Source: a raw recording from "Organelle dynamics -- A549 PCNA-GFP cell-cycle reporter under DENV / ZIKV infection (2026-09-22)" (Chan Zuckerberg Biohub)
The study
Live A549 human lung adenocarcinoma cells, endogenously tagged with PCNA-GFP, were left uninfected (well C2) or infected with dengue (C3) or Zika virus (C4) at MOI 5, with 70,000 cells seeded per well and 28 fields filmed per condition. Imaging was in 3D on the mantis label-free and light-sheet microscope.

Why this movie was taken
It is one of 28 fields from dengue well C3, part of a collection following a cell-cycle reporter during infection; nobody chose it for what it shows. Left: fluorescence, white = PCNA, a reporter of DNA replication foci in S phase. Right: label-free phase of the same field, one plane. No channel reports which cells are infected. 91 frames, 30 min apart, from 3 to 48 h after infection; virus was added before filming began. 0.227 µm per pixel. Fluorescence is a projection that may not span the cells' whole depth, shown at fixed contrast with gamma 0.55; the brightest parts can saturate. Bleaching, drift and focus are uncorrected. Fields of one well can overlap, so they are not independent replicates. Virtual-stain channels are not shown.

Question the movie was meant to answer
How, if at all, do PCNA signal and pattern, cell division, and cell number and shape change over these 45 h in the dengue-exposed well?

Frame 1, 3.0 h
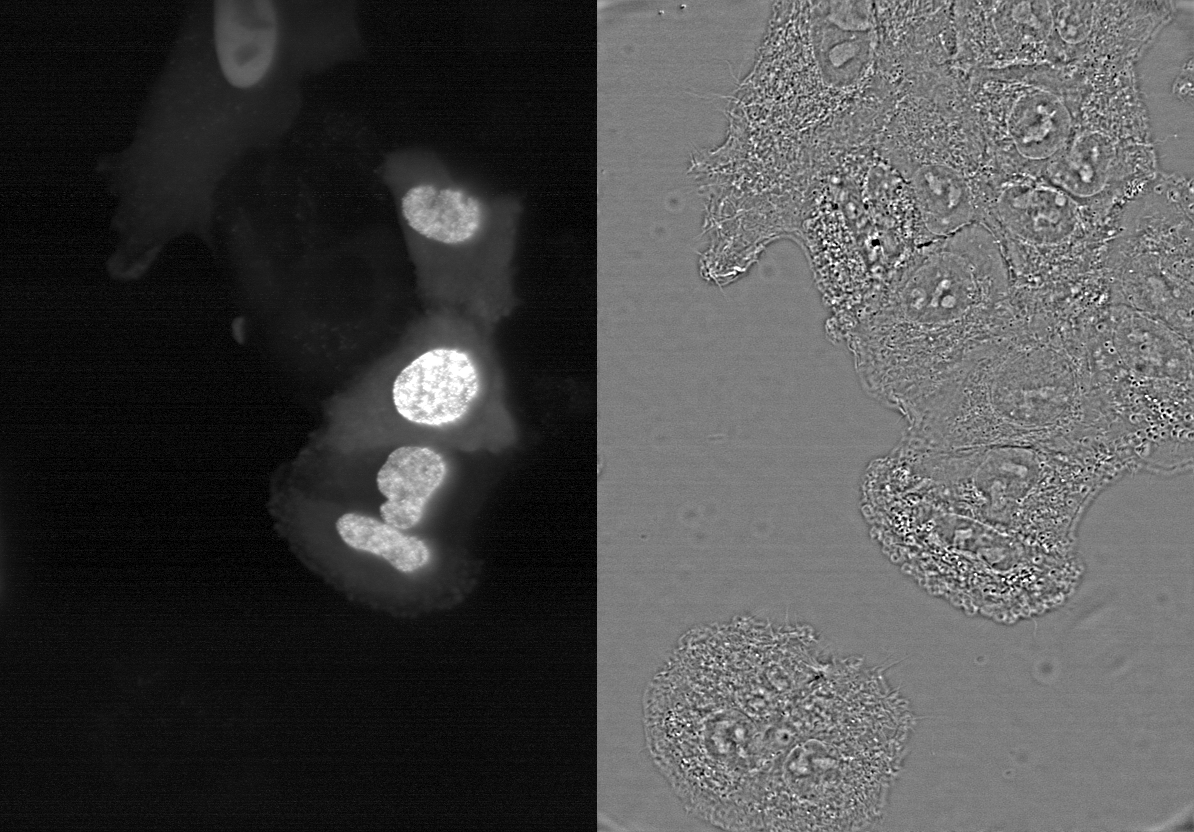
A549 cells, a lung carcinoma line, grow here as a flat epithelial island with free edges, beside a detached cell or small cluster containing at least two nuclei. PCNA is the sliding clamp that holds DNA polymerase on its template. It is diffuse in the nucleus in G1 and G2, gathers at replication sites in S phase, and normally disperses through the cell when the nuclear envelope breaks down at mitosis. Dengue is an RNA virus that replicates on ER membranes in the cytoplasm, so any effect on the host cell cycle would be indirect. At 3 h, entry and early translation are probably under way, but nothing here shows which cells are infected.

Only some cells carry detectable PCNA-GFP: phase reveals many nuclei, with prominent nucleoli, that have no matching signal, so the reporter follows a minority. Four labelled nuclei are granular, consistent with DNA replication. The brightest is densely speckled, though near saturation, so its brightness alone does not establish more replication. The lowest two, one lobed and one elongated, lie so close that they may share a cell. A fifth nucleus, at the island's upper edge, is smooth and dimmer with an unlabelled nucleolus, fitting G1 or G2. No cell is clearly in mitosis.

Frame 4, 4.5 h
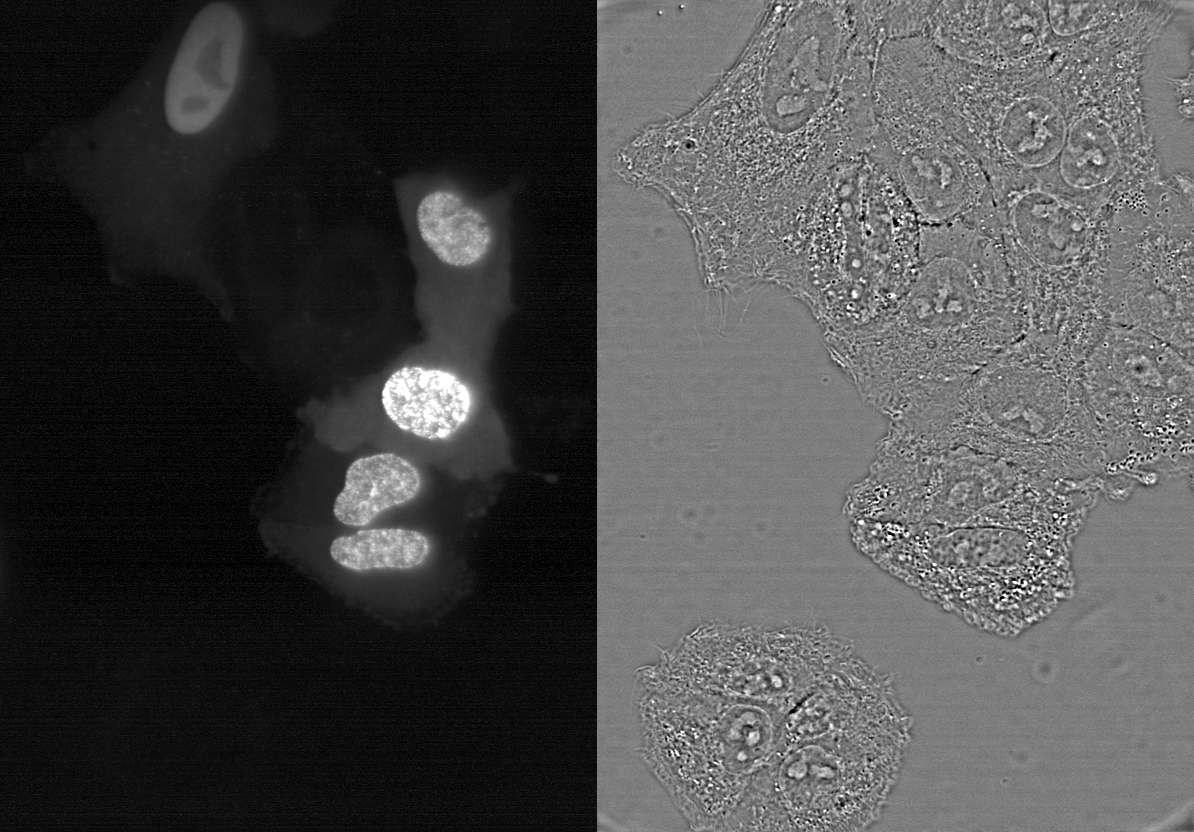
The brightest cell is probably advancing through S phase: its PCNA, densely speckled at 3 h, gathers stepwise into coarser, better-separated clumps with darker gaps by 4.5 h. In other mammalian cells, replication moves from many small early euchromatic foci to fewer, larger heterochromatic ones. Saturation and focus could exaggerate the contrast, but neighbouring nuclei do not coarsen as much. The other three granular nuclei keep a finer pattern, consistent with continuing replication, and the upper-edge nucleus stays smooth, so it has not visibly entered S.

The lowest two nuclei now lie apart with a boundary between them, favouring two cells over the shared cell I suggested earlier. The detached group now shows about four nuclei with seams between them, so it is a small cluster.

The upper-edge cell extends a protrusion over open substrate while its nucleus shifts along, fitting active migration. No division or death is visible, and nothing here can be assigned to dengue.

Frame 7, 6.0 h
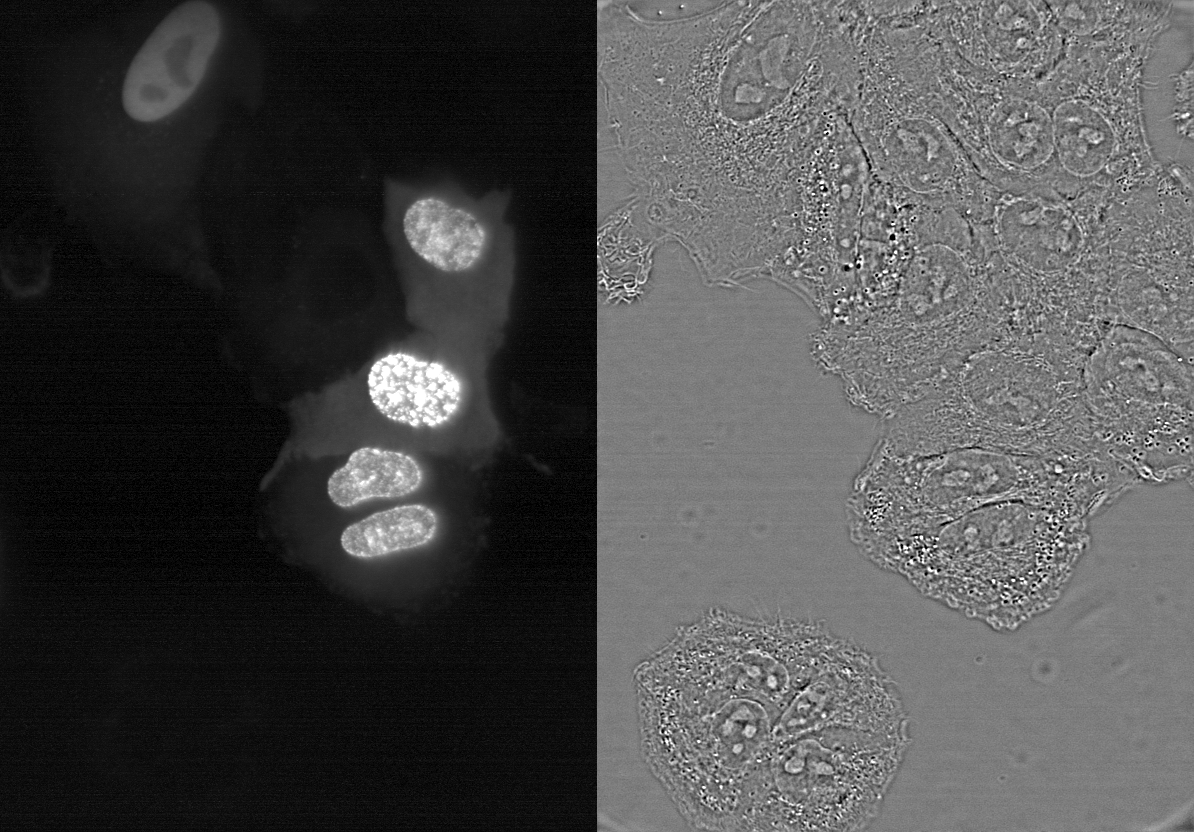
The brightest cell keeps moving through S phase: its PCNA sorts into coarser, rounder clumps with wider dark gaps, more distinctly at each half hour. This sustained change in one direction supports my earlier reading, with replication probably shifting toward larger heterochromatic domains, though saturation still hides the foci's true brightness. The lower two nuclei keep granular PCNA, with bright foci inside and a rim along the nuclear edge. That could reflect replication of peripheral chromatin in mid S, but the rim was already present at 4.5 h. The upper granular nucleus is still replicating, with only slightly patchier PCNA.

The upper-edge cell spreads into a broad, thin lamella as its nucleus travels the same way. Its cytoplasmic PCNA signal fades, probably because flattening leaves less cell depth, while its nucleus stays smooth and outside S phase. A ruffled edge, possibly a neighbour's, now reaches the open space below it.

The detached cluster still has about four nuclei. No mitosis or death is visible.

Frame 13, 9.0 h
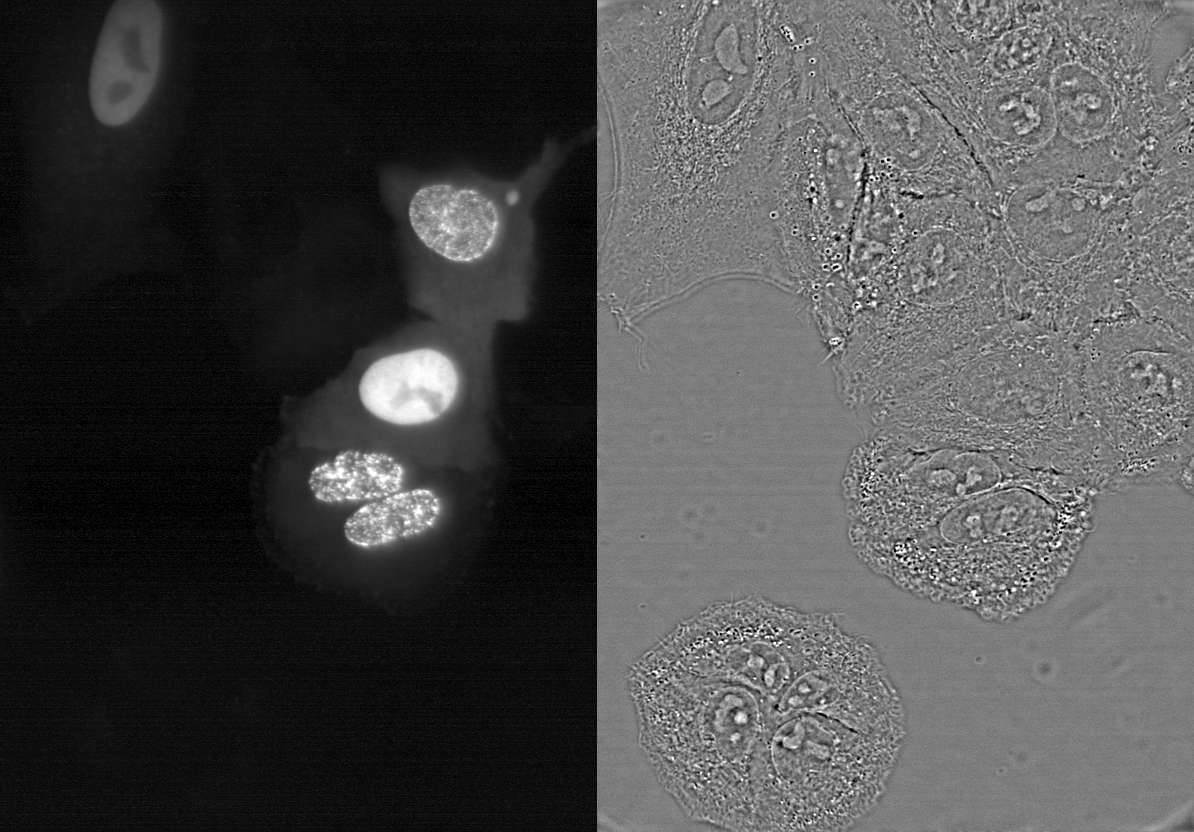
The brightest cell finishes S phase and enters G2. Its PCNA forms coarse, well-separated clumps at 7.5 h, shrinks to a few foci over a diffuse pool at 8.0 h, and is smooth with a dark nucleolus from 8.5 h. As the last forks terminate, clamps are probably unloaded into the nucleoplasm, so the nucleus stays bright after replication ends. This confirms the late-S reading.

The lower two nuclei follow together: from 8.5 h their fine foci and rim become discrete clumps, fitting a mid-to-late S transition. Such synchrony suggests recent sisters, or a binucleate cell, so my two-cell reading is less secure. The upper granular nucleus keeps fine foci and its cell extends a long process.

An unlabelled cell at the island's top probably divides: two rounded, adjoining cells appear at 8.0 h and have largely reflattened by 9.0 h. The upper-edge cell keeps migrating outside S. Replication and division thus continue in this dengue-exposed well, though infection of these cells is unknown.

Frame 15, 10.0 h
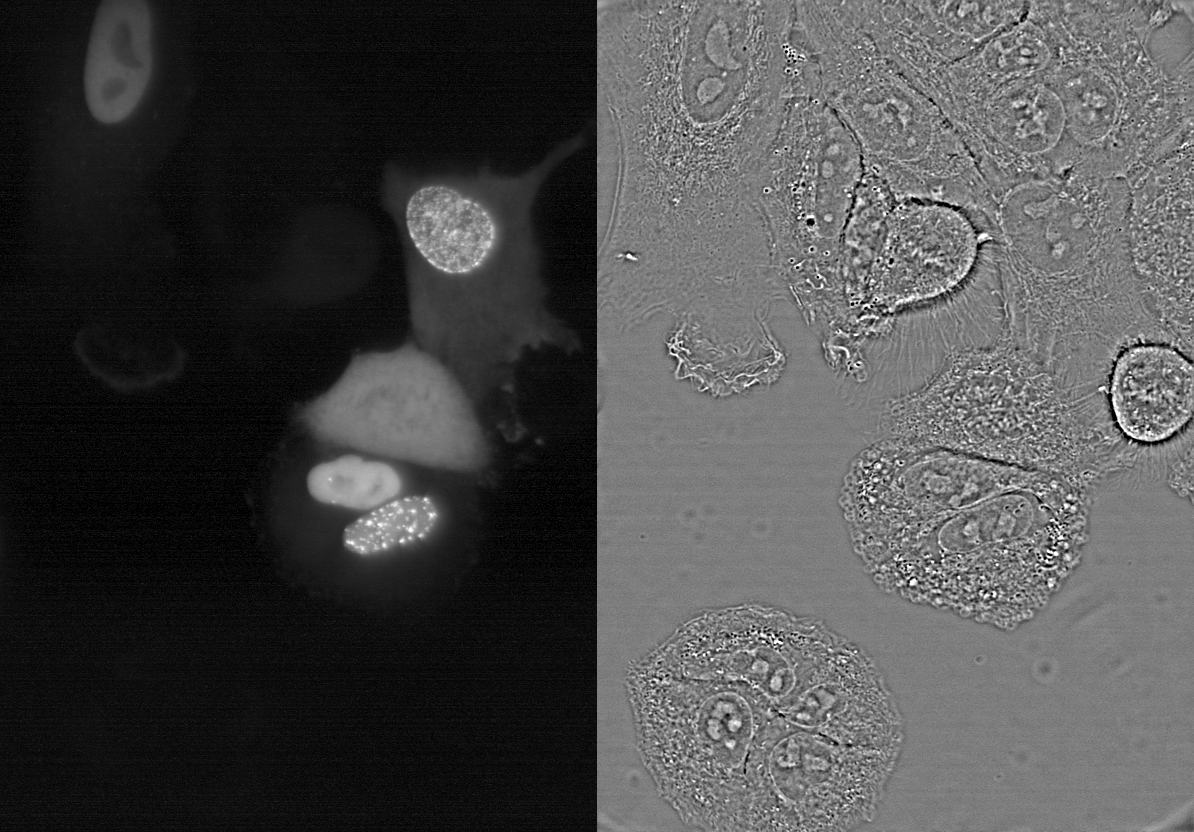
The brightest cell enters mitosis. Its PCNA stays nuclear through 9.5 h, then fills the whole cell by 10.0 h as the nucleolar gap disappears and the cell draws in its margins, showing that the nuclear envelope has broken down. Faint darker mottling at its centre is probably condensing chromosomes excluding PCNA. Smooth G2 lasted only about 1 to 1.5 h, which is short, though some late replication may have gone undetected.

The upper of the lower two nuclei finishes S phase, its clumps giving way to diffuse PCNA with a few residual foci, while its partner keeps discrete late-S foci. This lag slightly favours separate cells over shared cytoplasm. The upper granular nucleus gains a clearer peripheral rim, suggesting mid S.

Two cells without nuclear PCNA signal round up, trailing retraction fibres, probably for mitosis; one had already lost its distinct nucleoli at 9.5 h. A ruffling lamella, probably the upper-edge cell's, advances over open substrate. Cycling continues in this field.

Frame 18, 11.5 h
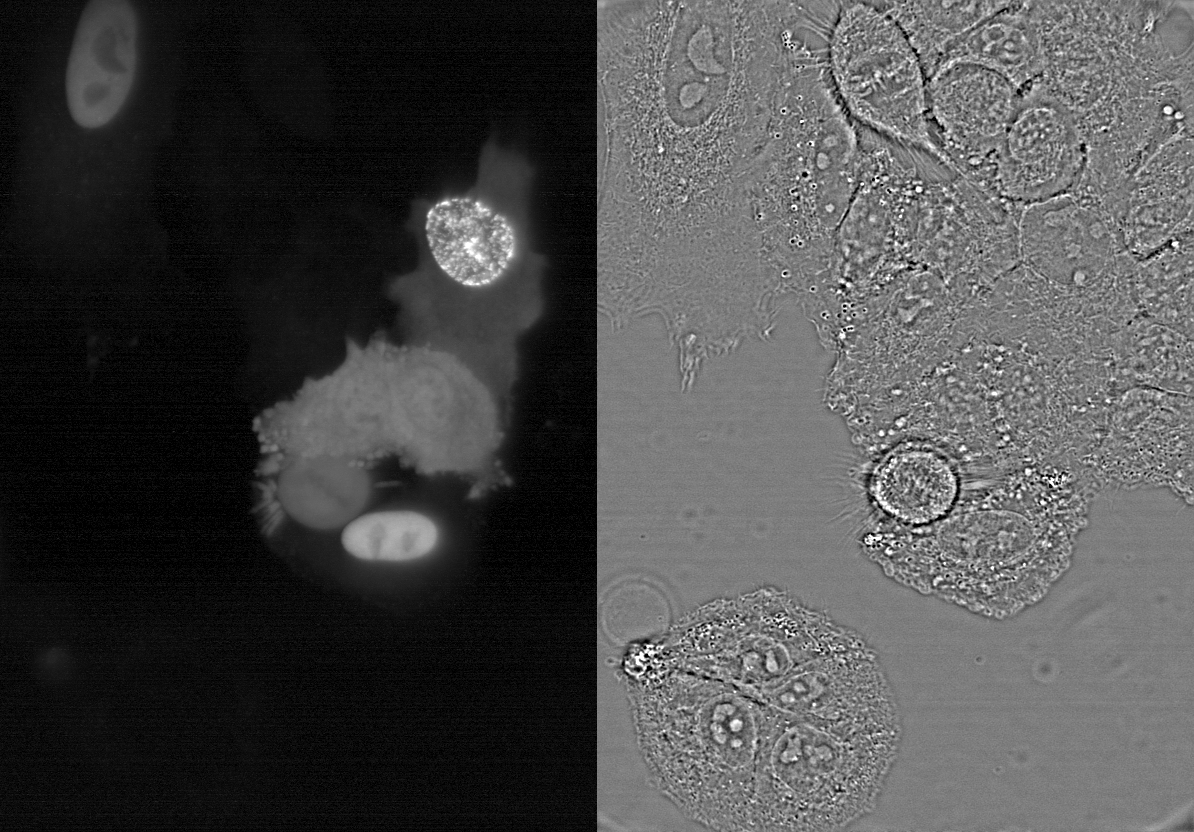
The brightest cell completes division quickly. By 10.5 h it is two blebbing lobes, as cortical contraction pushes cytoplasm outward late in mitosis, and by 11.0 h the daughters are respreading side by side. PCNA still fills both at 11.5 h, with only faint nuclear outlines, so nuclear import probably has not yet restored the nuclear pool.

The lower partner loses its late-S foci within half an hour, leaving both lower nuclei smooth at 10.5 h. By 11.5 h the upper one's cell has rounded up on retraction fibres with PCNA throughout; a dark band across it probably marks aligned chromosomes. Its partner stays flat with nuclear PCNA, in G2. Entering mitosis alone strongly supports two separate cells.

The upper granular nucleus coarsens, moving toward late S. Among cells without nuclear PCNA signal, the rounded cell at the right margin splits in two, and another pair and a cell with a chromosome plate appear near the top. Division remains frequent, whatever the infection status.

A granular body trailing a large pale bleb, probably a corpse or apoptotic fragment from outside the field, attaches to the detached cluster's free edge between 10.5 and 11.0 h. All four of the cluster's nuclei remain intact, so it is not one of its members.

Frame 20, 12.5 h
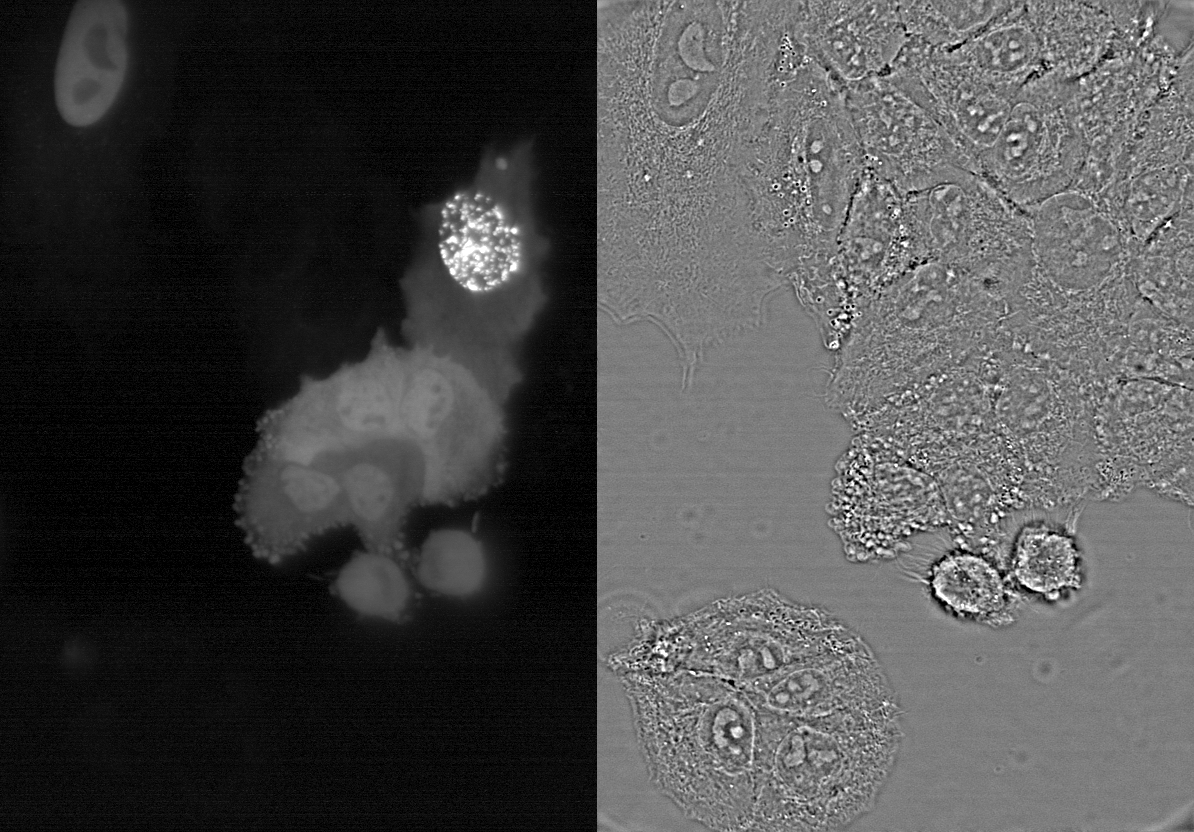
Both lower cells complete division half an hour to an hour apart, supporting recent sisters that still keep nearly the same cell-cycle timing. The first has cleaved by 12.0 h, confirming the metaphase reading, and its daughters are respreading with visible nuclei by 12.5 h. Its partner, flat with nuclear PCNA at 11.5 h, is round on retraction fibres with PCNA throughout at 12.0 h and two round daughters at 12.5 h. Smooth G2 again lasted only about 1 to 1.5 h, so short G2 may be normal here. Three divisions have taken labelled cells from five to eight.

The first-divided daughters rebuild their nuclear pool gradually: nuclei rise only modestly above cytoplasm, nucleoli reappear and no foci form, fitting import in early G1.

The upper granular nucleus enters late S, its PCNA forming discrete rounded clumps by 12.5 h. The upper-edge nucleus stays smooth. Rounded unlabelled cells near the top have reflattened. Nothing suggests arrest or death so far, though infection remains unassigned.

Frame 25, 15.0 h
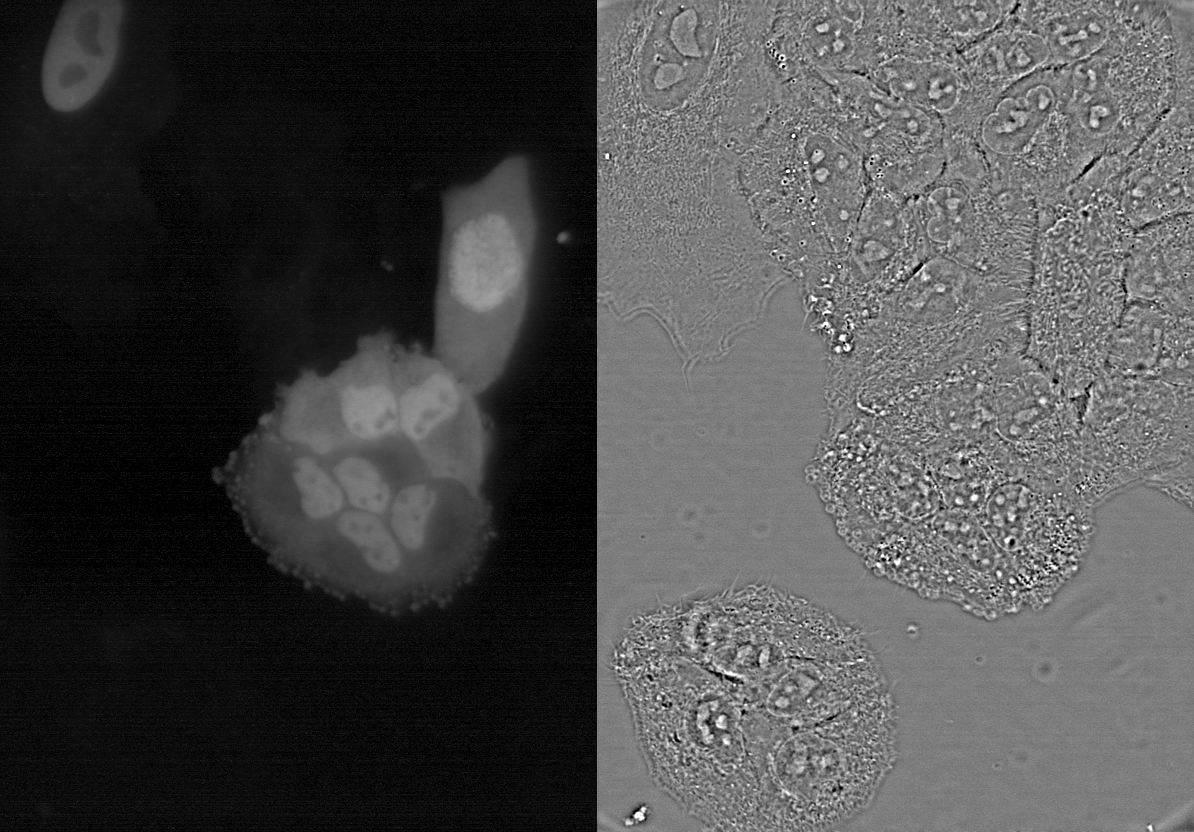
The last of the four cells first seen in S phase finishes replication and enters mitosis. Its PCNA clumps thin to a few foci over a diffuse pool at 13.0 h and are almost gone by 13.5 h, and the smooth nucleus shows dark nucleoli through 14.5 h. By 15.0 h PCNA has spilled into the cytoplasm, the nucleoli have vanished and the cell has drawn in its margins. The former nuclear area remains brighter and mottled, probably because envelope breakdown was caught before mixing finished, with condensing chromosomes excluding PCNA. Smooth G2 again lasted about 1 to 1.5 h.

The last-divided daughters respread within half an hour and show nuclei at 13.0 h. All six daughters now hold nuclear PCNA increasingly above cytoplasm, with nucleoli and no foci, fitting continued import in G1. The upper pair stays brighter than the lower four, probably reflecting inherited reporter level.

The upper-edge nucleus remains smooth, now outside S for 12 h. No death or arrest attributable to dengue is visible.

